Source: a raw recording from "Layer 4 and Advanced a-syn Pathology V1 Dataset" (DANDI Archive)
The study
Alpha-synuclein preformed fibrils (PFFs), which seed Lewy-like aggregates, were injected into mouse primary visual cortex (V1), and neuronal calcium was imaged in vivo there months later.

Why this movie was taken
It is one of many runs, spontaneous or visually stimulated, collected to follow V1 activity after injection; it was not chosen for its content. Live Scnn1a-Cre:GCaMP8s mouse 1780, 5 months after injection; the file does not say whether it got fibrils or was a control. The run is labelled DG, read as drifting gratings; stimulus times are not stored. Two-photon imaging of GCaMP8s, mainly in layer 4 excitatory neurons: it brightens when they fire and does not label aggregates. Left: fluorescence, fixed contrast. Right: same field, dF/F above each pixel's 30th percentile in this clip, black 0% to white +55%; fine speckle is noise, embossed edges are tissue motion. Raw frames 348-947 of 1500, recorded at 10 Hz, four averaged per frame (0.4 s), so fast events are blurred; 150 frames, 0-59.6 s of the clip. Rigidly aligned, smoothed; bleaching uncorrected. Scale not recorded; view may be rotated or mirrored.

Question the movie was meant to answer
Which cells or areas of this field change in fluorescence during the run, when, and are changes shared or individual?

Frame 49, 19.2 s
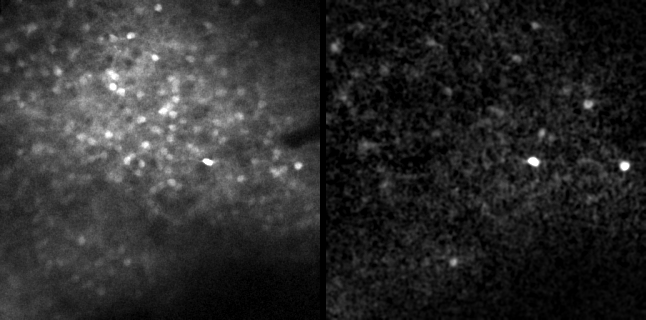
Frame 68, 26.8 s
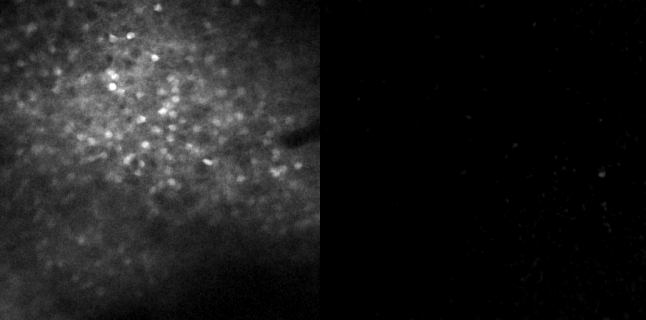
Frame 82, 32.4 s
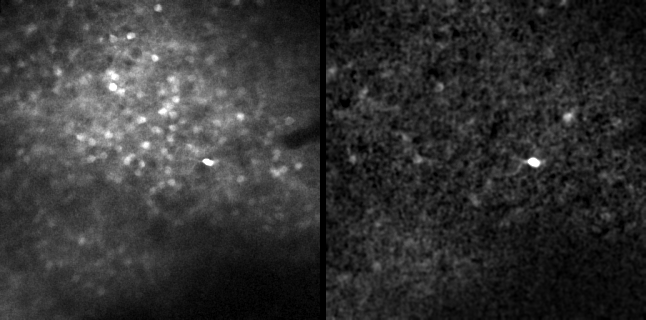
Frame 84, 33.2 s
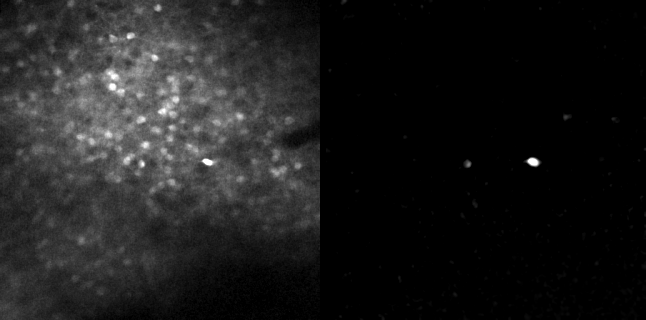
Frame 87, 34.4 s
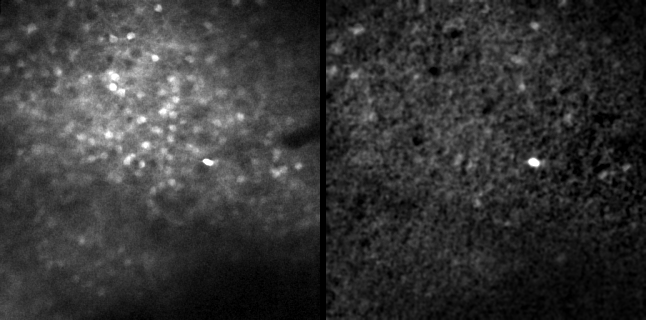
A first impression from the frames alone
Possible ~4 s cadence in the dominant neuron's troughs and in other cells' recurrences. The notes time the dominant neuron's weakenings at 12.8, 16.8 and 20.8 s, exactly 4 s apart. Later pauses at 36.8, 44.8 and 48.8 s fall on the same grid, and a weakening at 29.2 s is close to it. The near-vessel cell stands out at about 11.6, 15.2 and 19.2 s, and the edge pair around 17.6-18.4 and 21.6 s. Inference: a hidden grating cycle or trial cadence, or an intrinsic slow rhythm. Against it, the dominant neuron also weakens at 38.4 and 40.0 s, and the grid was chosen after seeing the times. Display saturation hides possible troughs, including around 32.8 s. If real, it could recover stimulus timing that the file lacks.

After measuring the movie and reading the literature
Hidden four-second rhythm in visual stimulation runs
In all four mouse visual cortex runs labelled as grating runs, but in neither of two spontaneous runs, cell signals keep time with a four-second rhythm, which is probably the stimulus schedule that the files do not store.

The decisive test, matching activity to stimulus records, cannot be run because the files hold none. What can be tested is whether a 4 s rhythm exists, where, and whether processing could have made it.

It exists. Neurons in visual cortex that are shown a repeating picture should keep the same place in each cycle. I asked whether sites keep the same phase in both halves of each one-minute clip. With 0.25 Hz taken from the first reader, it is the best of 108 scanned frequencies in 4 of 4 grating-labelled runs from three mice, and unremarkable in 2 of 2 spontaneous runs, one from the same mouse as this clip. It remains best in 4 of 4 after removing surrounding, whole-field and dark-pixel signals (p = 0.002-0.015; spontaneous 0.66, 0.90).

The evidence named by the reader is weaker. The dominant cell is clipped for much of the run. In its unsaturated rim, 5 of 10 major dimmings fall on the proposed grid, and a spectral peak as strong appears somewhere in 41-42% of random slow traces. One of three other named cells is clearly rhythmic. This clip is the weakest of the four: 2 of 127 sites pass correction, and 17 of 127 uncorrected against 13 of 138 in the same mouse's spontaneous run. Without the other movies it would not be convincing.

Could processing have made it? Four seconds is ten decoded frames, but spontaneous clips were made the same way. Timed from run start, the four field rhythms agree (resultant 0.97, p = 0.005); from clip start they do not (0.51), though only the 1001 clip separates these clocks, and phases wander by 0.4-0.9 s between halves. Averaging four frames could fold a rhythm near 2.25 or 2.75 Hz onto 0.25 Hz; this needs raw frames and remains open. Motion does not explain it. Some monitor light may reach the detector in three runs, but it cannot explain rhythm left after its removal.

I infer a stimulus cycle of 4 s, started with acquisition. Whether it is a grating plus gap or a continuous slow stimulus is untested; an OFF group was partly a subtraction artefact and no direction order was recovered.

The record states no cycle and I found no paper on this dataset. The nearest paper opened uses 3 s gratings and 5 s grey with recorded timing. The biology is ordinary; only this dataset's timing is new. Nothing here tests alpha-synuclein.

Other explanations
1. Intrinsic or arousal rhythm (about 0.04). For: broad slow power in spontaneous runs. Against: the same 0.250-0.251 Hz in 4 of 4 DG runs, none in 2 of 2 spontaneous, run-start alignment across mice.
2. Chance grid chosen after seeing times. Live for the dominant cell alone (any-frequency p 0.41-0.42, onsets p 0.40); about 0.01 for the population, which replicates in three further movies.
3. Compression or clip-making (4 s = 10 decoded frames), about 0.02. Against: spontaneous clips made alike lack it; run-start alignment 0.97 versus clip-start 0.51, though only 1001 separates them.
4. Aliasing by the four-frame (0.4 s) averaging: a raw rhythm near 2.25 or 2.75 Hz would fold to 0.25 Hz, weakened about 8-fold or more. A monitor/scan beat could also be slow. Not testable without raw frames; about 0.05. A 2 Hz drift would fold to 0.5 Hz, so the 0.5 Hz power in some DG runs is not proof of a harmonic.
5. Monitor light in the detector: about 0.02 as sole cause, 0.3 as contributor. For: dark pixels carry 0.25 Hz in DG (4.8-13x) but not spontaneous (0.4-1.3x); additive intercept 0.8-1.0 in 3 of 4 DG runs. Against: amplitude rises with tissue brightness (r 0.60-0.82); sites stay rhythmic after dark-pixel, field and ring signals are removed. A leak would still mean a 4 s stimulus.
6. Motion (below 0.02): shifts sd 0.15-0.29 px, no common peak, survives regression.
7. Continuous 0.25 Hz drift or another 4 s element instead of trials: about 0.2 given a stimulus.

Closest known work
Nearest: PMC6448874 (passages opened). Two-photon V1 layer 2/3, anesthetized mice, 8 grating directions, 3 s grating + 5 s grey, monitor gated to avoid light leak. Same: regular grating cycle driving V1 calcium. Differs: 8 s cycle, recorded timing, no blind recovery. Left as new: only the 4 s cycle of this dataset, recovered from fluorescence.
PMC6971207 (passages opened): layer 4 V1, 3 s drift + 5 s grey; same layer and stimulus class, known timing, no fibrils.
PMC8909986 (passages opened): V1 layer 2/3, 2.5 s grating + 2.5 s grey; known timing.
PMC7092962 (passages opened): responsiveness rises towards layer 4; no periodicity analysis in the passages read.
PMC8643497 (passages opened): fibril-seeded mice, somatosensory layer 2/3, spontaneous and whisking activity; no gratings found.
PMC9629826 (passages opened): V1 gratings, background only.
PMC4299654 (not opened; abstract): stimulus-triggered analysis toolbox with known stimuli.

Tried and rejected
- Antiphase ON/OFF groups: seen after subtraction, but a single cluster without it in the main and 1151 runs; partly made by subtracting rhythmic neuropil. Not claimed.
- 32 s (8-trial) direction sequence: a hint in 1001; lag-8 correlation after removing the cycle mean 0.057 in 1001, negative in the other 3 DG runs.
- Population onset counts by cycle phase: spontaneous as uneven as DG.
- Cross-site phase coherence at 0.25 Hz: rank 1 only in 1151, 2 in 1001, low in both 1780 DG runs.
- Mean site power ratio at 0.25 Hz: second-highest bin, not highest, in the second 1780 run, third by the code's count in 1001, where the top bins are the slow end of the spectrum.
- High-passed power gives a broad hump near 0.25 Hz in spontaneous runs (filter effect); hence the split-half test.
- Fraction of sites >3x AR(1): 12% main against 10% in 1780 spontaneous.
- First motion script failed, rerun in a check.

